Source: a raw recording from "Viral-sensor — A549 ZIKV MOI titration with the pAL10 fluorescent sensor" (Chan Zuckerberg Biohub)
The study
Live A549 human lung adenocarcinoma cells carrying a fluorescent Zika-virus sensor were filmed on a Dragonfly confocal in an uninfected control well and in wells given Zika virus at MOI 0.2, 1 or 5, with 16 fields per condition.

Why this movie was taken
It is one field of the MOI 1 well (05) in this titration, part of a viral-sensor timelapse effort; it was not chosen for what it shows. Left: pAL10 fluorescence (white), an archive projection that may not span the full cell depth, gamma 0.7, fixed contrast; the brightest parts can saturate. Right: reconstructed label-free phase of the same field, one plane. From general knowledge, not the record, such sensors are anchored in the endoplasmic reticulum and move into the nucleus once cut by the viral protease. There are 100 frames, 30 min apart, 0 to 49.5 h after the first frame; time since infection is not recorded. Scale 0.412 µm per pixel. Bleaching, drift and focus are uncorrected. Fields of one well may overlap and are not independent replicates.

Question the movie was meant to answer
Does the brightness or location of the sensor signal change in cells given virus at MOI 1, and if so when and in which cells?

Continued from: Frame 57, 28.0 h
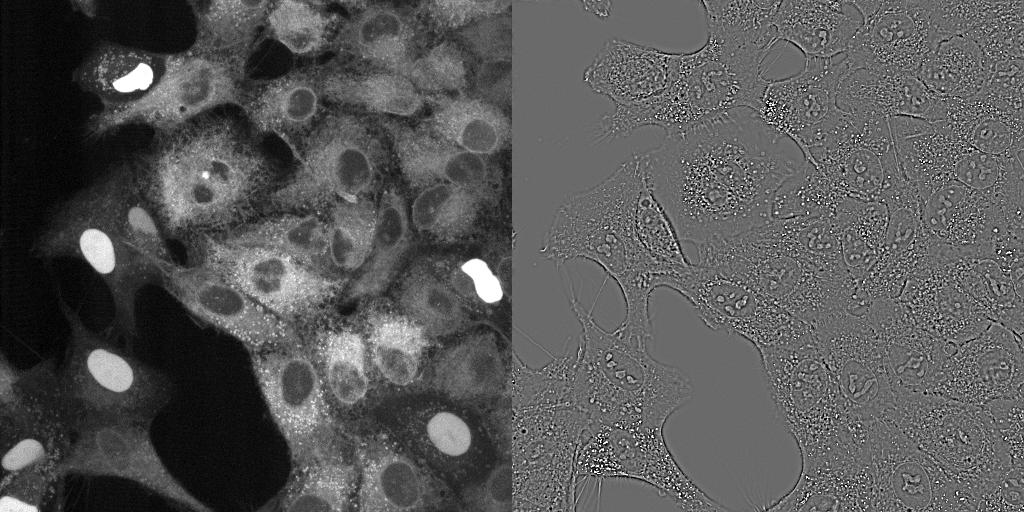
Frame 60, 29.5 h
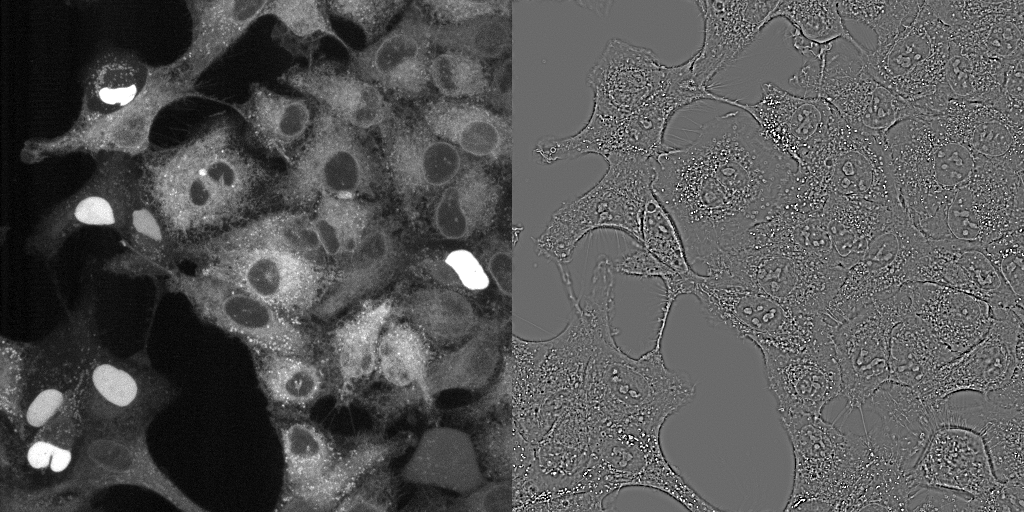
The freed sensor in one responding lower-island cell abruptly leaves its nucleus. That nucleus is still sharply filled at 28.0 h, but by 28.5 h the signal is spread evenly through the whole cell, and it stays so as the cell becomes compact and polygonal by 29.5 h. Mixing this fast suggests the nuclear envelope opened and the now-soluble sensor was diluted into the cytoplasm. Mitotic entry would explain it, as would envelope rupture in a damaged cell; daughters with refilled nuclei would favour mitosis. Loss of nuclear signal here therefore does not mean cutting stopped.

A lower-margin cell divides in the uncut pattern: its nucleus becomes an irregular dark zone at 28.5 h, and by 29.5 h two daughters have dark, rimmed nuclei.

The spindle's nucleus stays filled and sharply bounded, strengthening that call. The strand responders draw apart to thin tethers, and the saturated corner nucleus is deeply cleft. The tip cell's nucleus is crescent-shaped beside a round dark region, perhaps a vacuole or swollen membranes displacing it.

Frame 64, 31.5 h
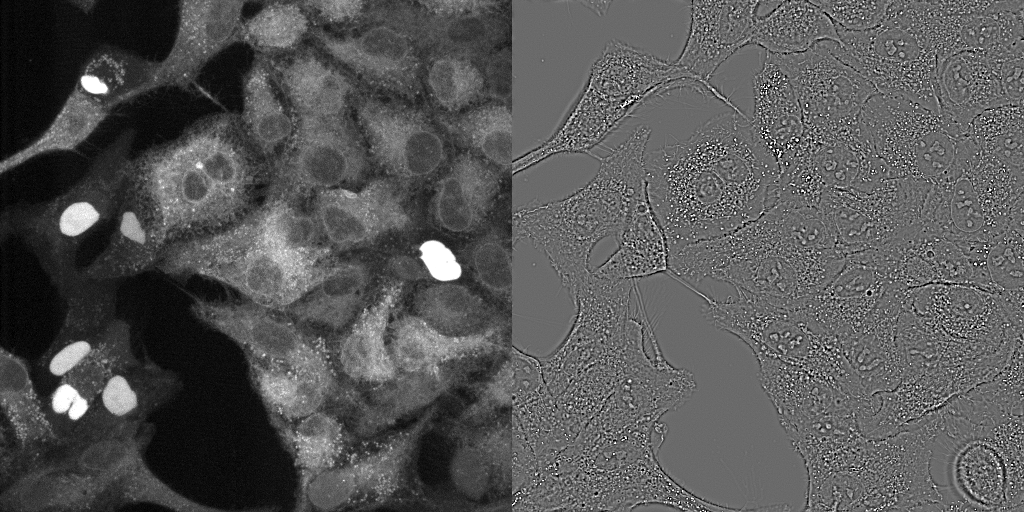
The lower-island cell that lost its nuclear signal has rounded up, as expected if its freed sensor dispersed on mitotic entry. From 30.0 h its phase outline is tall and round and its sensor stays dim and spread throughout. No daughters are visible by 31.5 h, however, so a delayed mitosis or rounding before death both remain open.

Established responders keep their freed sensor in the nucleus, and no new nucleus fills convincingly: other nuclei grey at 30.0 h, darken again by 31.0 h and grey once more. In the lower strand, three filled nuclei draw around a rounded, punctate zone, and the saturated nucleus becomes more deeply lobed. Remodelled membranes could be pushing on these nuclei, or the cells may be crowding or fusing; the frames cannot tell.

Responding cells still migrate. The lower strand group extends a dim sheet that rejoins its upper neighbour by 31.5 h, the spindle cell spreads into a triangle, and the tip cell and its neighbour elongate together.

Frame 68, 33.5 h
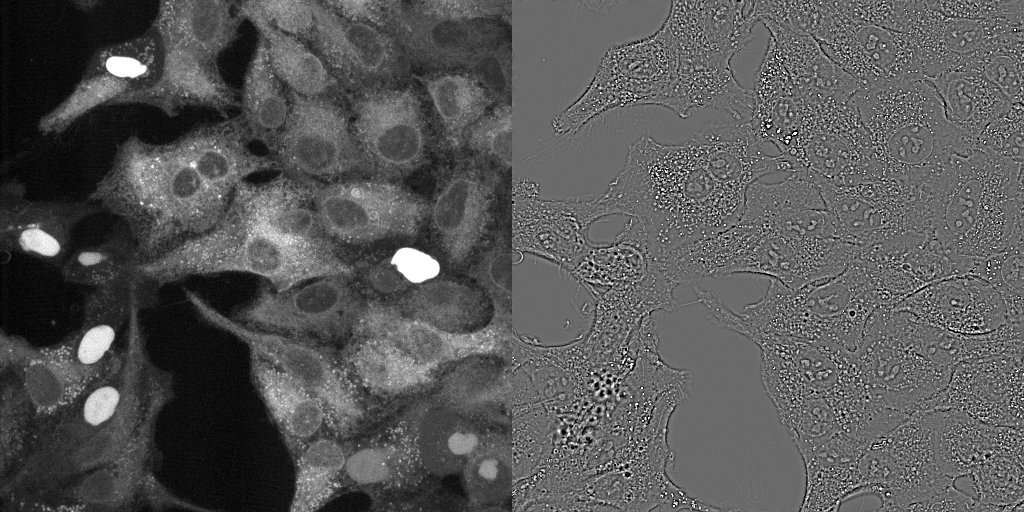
One cell with strong sensor cutting now dies. The deeply lobed nucleus in the lower strand, saturated at 31.5 h, collapses by 32.0 h to a faint ragged body with a small bright clump, while phase shows the cell shrunken and lumpy. By 32.5 h its fluorescence is gone and only dark granules remain, lying among its neighbours. Such rapid loss suggests the membranes ruptured and freed sensor leaked out. Virus-induced death is plausible but not proven; adjacent filled nuclei persist.

The rounded lower-island cell instead completed mitosis: two cells with moderately filled nuclei appear by 33.0 h and persist at 33.5 h. Cut sensor therefore dispersed at division and returned to both daughter nuclei, so early damage is no longer needed.

The spindle-derived cell's nucleus shrinks and turns irregular from 32.5 h as its cytoplasm becomes coarsely vesicular, probably stress. The tip cell rounds at 32.0 h and respreads. A smooth lower-island nucleus, evenly brighter than its cytoplasm, is a possible new responder.

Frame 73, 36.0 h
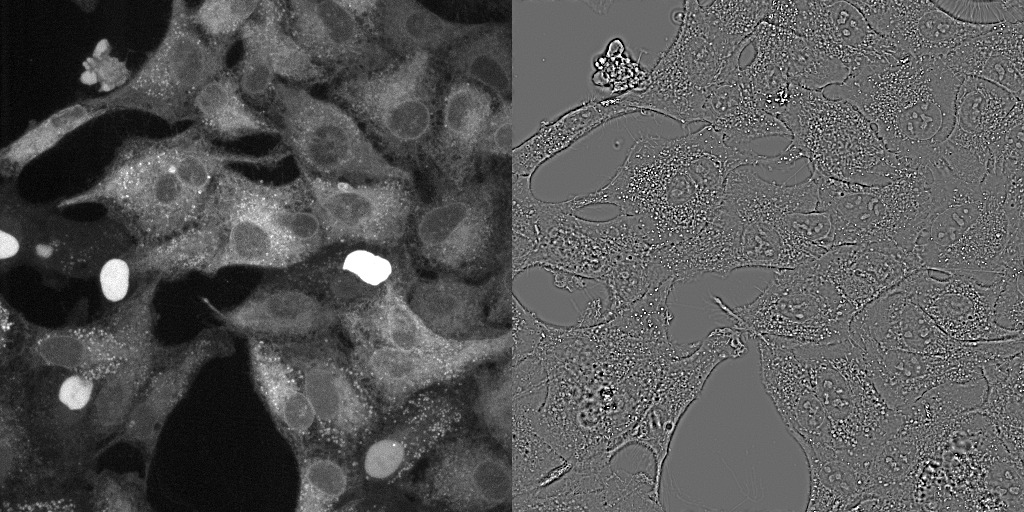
Strong sensor cutting now ends in death for the tip cell, the first convincing responder. Its saturated nucleus is smaller and ragged at 34.0 h. By 34.5 h it is gone and the cell is a cluster of blebs with modest, evenly spread signal, as expected if the nuclear envelope failed and freed sensor dispersed. The cluster tightens, then bulges by 36.0 h without respreading, so this is no longer the reversible contraction seen before. Apoptosis fits; Zika as its cause is plausible but unproven. Its touching neighbour survives with a dark, rimmed nucleus.

The two lower-island daughters with refilled nuclei die within about three hours of dividing. Both nuclei are still intense and notched at 34.5 h; one cell is a shrunken, lumpy body without nuclear signal at 35.0 h, and the other collapses to a faint speck among coarse vesicles at 35.5 h. The spindle-derived cell's shrunken nucleus is lost from view at 35.0–35.5 h; a small faint body at 36.0 h leaves its fate unclear.

The smooth lower-island nucleus stays evenly filled, strengthening it as a new responder. Other strong responders persist, so nuclear filling does not set one fixed time to death.

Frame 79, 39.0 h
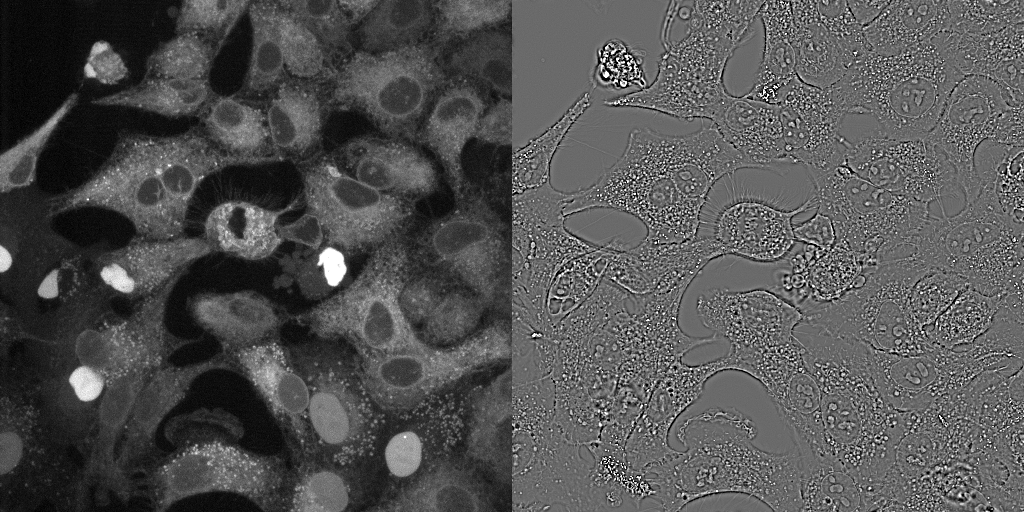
Sensor cutting is now reaching more cells, while another strong responder collapses. In the lower island, two neighbouring nuclei that were grey at 36.0 h become evenly brighter than their cytoplasm by 38.0–39.0 h, as expected if NS2B-NS3 is freeing sensor there. The smooth nucleus nearby brightens slightly further, and an edge nucleus at lower left may be joining.

The mid-island cell with a saturated nucleus is the first lower-island responder, displaced inward since 15 h. It stays flat through 38.5 h, then by 39.0 h has a shrunken, ragged nucleus among dim blebs, suggesting abrupt death about a day after its nucleus filled. In the left strand, one filled nucleus crumples from 38.0 h, and a small angular one sits in the spindle-derived cell, now swollen with vacuoles from 37.0 h. In other work, Zika-infected cells form large ER-derived vacuoles before a paraptosis-like death (PMC6971992), but vacuoles alone do not show that here. The tip cell never respreads, supporting death.

Uncut cells keep dividing: three mitoses finish, and at least the upper-island daughters regain dark, rimmed nuclei. The bright cell beside the collapse rounds up at 39.0 h around a dark, chromosome-like zone, so this rounding is probably mitosis rather than damage.

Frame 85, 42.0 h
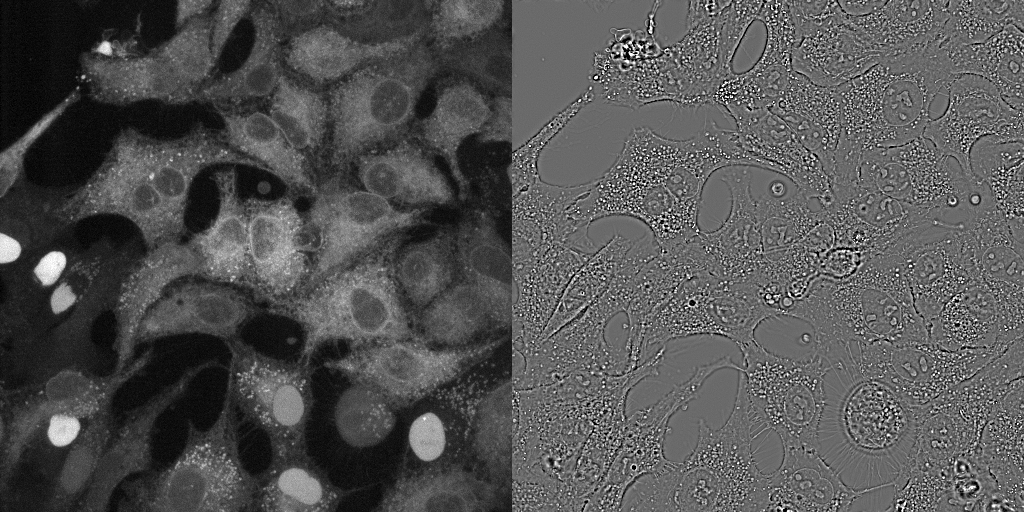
Sensor cutting spreads to another lower-island cell, while a recent responder loses its nuclear signal suddenly. One of the two neighbours that filled by 39.0 h brightens to 40.5 h and dims slightly at 41.0 h. By 41.5 h its signal is dispersed through the cell, and by 42.0 h the cell is a round, fibre-anchored body. This repeats the earlier responder that then produced refilled daughters, so mitotic entry is likely, though no daughters have appeared and rounding before death stays possible. The other neighbour keeps brightening and the smooth nucleus stays evenly filled. Beside them a nucleus still rimmed at 39.5 h is evenly filled by 41.0–41.5 h, as expected from fresh NS2B-NS3 release. A dim lower-left cell may be joining more weakly from about 41.5 h.

The collapsed mid-island cell did die: its ragged nucleus shrinks to a speck by 41.0 h and vanishes, leaving blebs among its neighbours. A spread cell moves against the tip cell's dwindling remains, perhaps clearing them.

The bright cell beside the collapse completed mitosis: two daughters by 39.5 h, then spread cells with rimmed, unfilled nuclei. In the strand, the crumpled nucleus looks small at 40.0–40.5 h but larger and intense by 41.0 h, and the vacuoles nearby are less prominent, so neither cell has collapsed yet.

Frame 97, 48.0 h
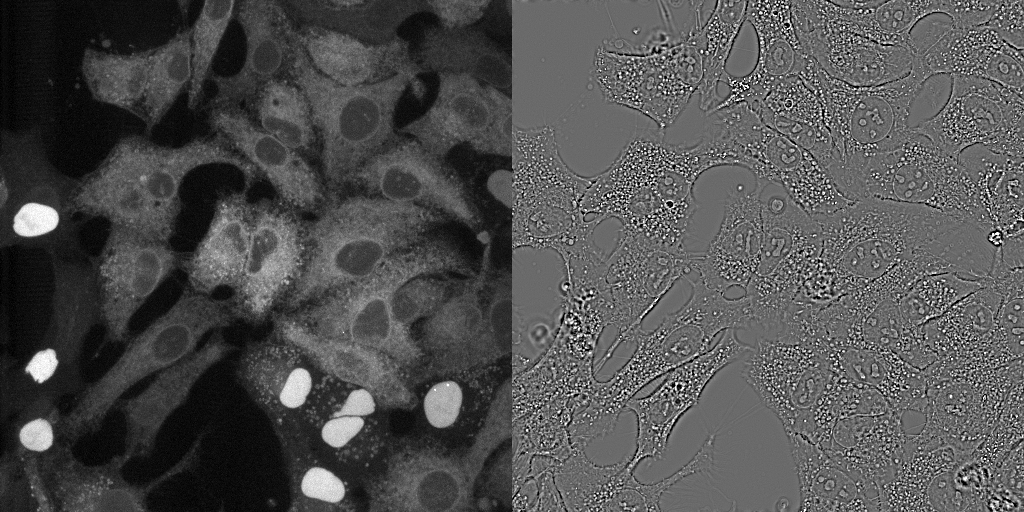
Sensor cutting survives another division. The round lower-island cell was in mitosis: two daughters are visible at 42.5 h, hold bar-like, moderately bright nuclei by 43.0 h, and by 44.0 h these are sharply filled, facing each other, then intensify through 48.0 h. Freed sensor therefore re-entered both nuclei within about an hour, probably by import as their envelopes re-formed, and NS2B-NS3 likely kept cutting. Two neighbouring responders brighten by more than half as their ER haze thins, without reaching the display ceiling, while the smooth nucleus holds a steady level; cells higher in the island keep dark, rimmed nuclei. A dim lower-left cell also keeps an evenly filled, modestly bright nucleus until it leaves the field.

In the left strand, the angular nucleus holds its signal to 43.5 h, is a faint disc at 44.0 h and is gone by 44.5 h, when a rounded, lumpy body appears there in phase. That vacuolated, spindle-derived cell probably died. The adjacent saturated nucleus stays smooth to 46.0 h but is smaller and ragged by 48.0 h, resembling nuclei that later collapsed, though its loss is not yet seen.

The tip cell's last bright clump disappears by 47.0 h, through clearance or detachment.

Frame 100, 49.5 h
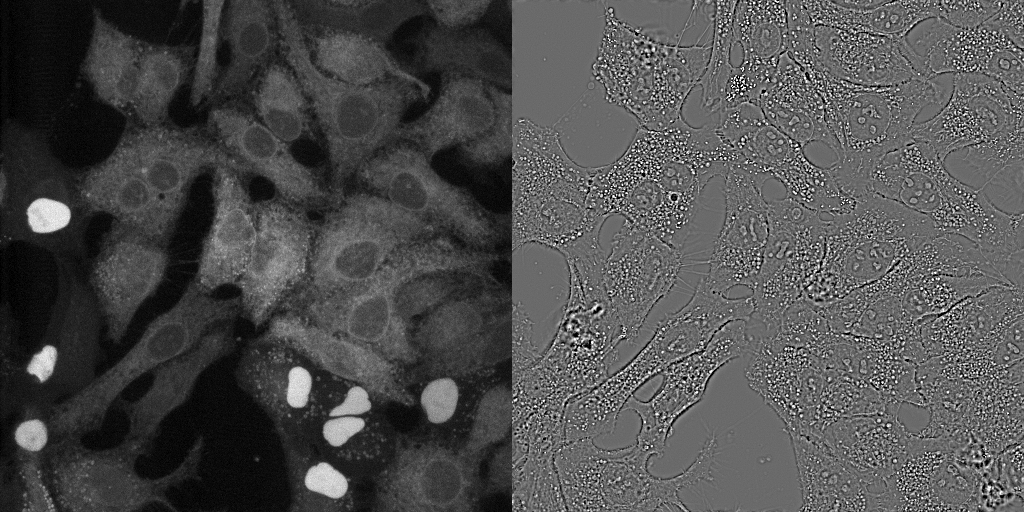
Sensor cutting does not visibly reach any new cell by the end, but every strongly responding nucleus still in view stays filled. The lower-island daughters keep sharply bounded, intense nuclei that become more notched, and a neighbouring responder's nucleus indents, while their cytoplasm holds puncta rather than an ER network. Freed sensor is therefore still held inside intact envelopes. The ragged strand nucleus remains intense, though it has shrunk by about a tenth since 48.0 h; it has not collapsed. A dark notch in the nucleus below it at 49.0 h is gone by 49.5 h, probably a passing deformation.

Most island nuclei are dark at 49.0 h and grey with rims at 49.5 h, the familiar fluctuation, and these cells still migrate.

In this field, sensor relocation begins convincingly around 11.5–13 h, stays confined to a minority, passes through division, and often, but not always, precedes death. Three uninfected fields of the same experiment show no lasting nuclear filling, so the change goes with exposure to Zika and fits NS2B-NS3 activity.

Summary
These A549 cells hold their sensor on the ER and nuclear envelope, so an uncut cell shows a lacy network around a darker nucleus (0.0 h). If NS2B-NS3 cuts the sensor, the freed fluorescent part should enter the nucleus. The first convincing filling, in the tip cell, begins around 11.5–13 h and climbs through 15 h as its ER haze thins. Lower-island cells follow from 14.5–15 h and the strand pair by 17 h. More lower-island cells fill between about 33 and 41.5 h. Most cells keep rimmed, unfilled nuclei and continue migrating and dividing. Responders also move, and two divide, dispersing freed sensor and regaining it in daughter nuclei. Several later collapse: a strand cell at 32–32.5 h, the tip cell at 34.5 h, both daughters of the first responder division at 35–35.5 h, the first lower-island responder at 39 h and a vacuolated strand cell at 44–44.5 h. Others remain attached with intense nuclei at 49.5 h, so strong filling does not set a fixed time to death.

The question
Largely answered for this field. The sensor clearly changes location, and nuclear brightness rises steeply, in a minority of cells. Compare the rimmed, darker nuclei at 0.0 h with the tip cell at 15.0 h, the strand pair and lower-right nuclei at 24.0 h, and the lower-island group at 49.5 h. Onset is staggered, from about 11.5–13 h to about 41 h after filming began. Weaker greying is not reliable, because many rimmed nuclei fluctuate reversibly. Three uninfected fields show no nucleus that stays filled, whereas another MOI 1 field and an MOI 5 field show the same filling, so the change goes with virus exposure. That protease cutting causes it in each cell is still an inference: there is no independent infection marker, and time since infection is unknown. One field also cannot give the well's response rate.

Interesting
1. Cut sensor passes through mitosis, but not always safely. It disperses at 28.5 h and 41.5 h, and daughter nuclei are filled by 33.0 h and 44.0 h. The first division took about 3.5 h, against an hour or less in uncut neighbours, and both daughters died within about three hours; the second was quick and its daughters survive. Zika causes mitotic defects and death of progeny in neural progenitors (PMC5180086), so infected A549 cells may behave alike, but two divisions cannot show it. A chromatin marker, lineage tracking and staining for Zika protein would test it. An unfilled cell also stayed round for at least 7.5 h and became binucleate, so slow mitosis here need not follow cutting.

2. Strongly filled nuclei often become notched or lobed while cytoplasmic sensor shifts from network to puncta. Remodelled ER could be deforming them, but turning, crowding or sensor depletion could contribute. The shape change is clear, its cause uncertain. Lamin, an independent ER marker and viral dsRNA imaged in three dimensions, with a protease-dead control, would help.

3. Late responders cluster in the lower island, yet the tip cell's touching neighbour stayed unfilled through the tip cell's death. Inheritance, local spread and unequal susceptibility could all contribute. Confidence is low from one field; lineage maps across fields, with virus-neutralizing antibody added after infection, could separate inheritance from extracellular spread.

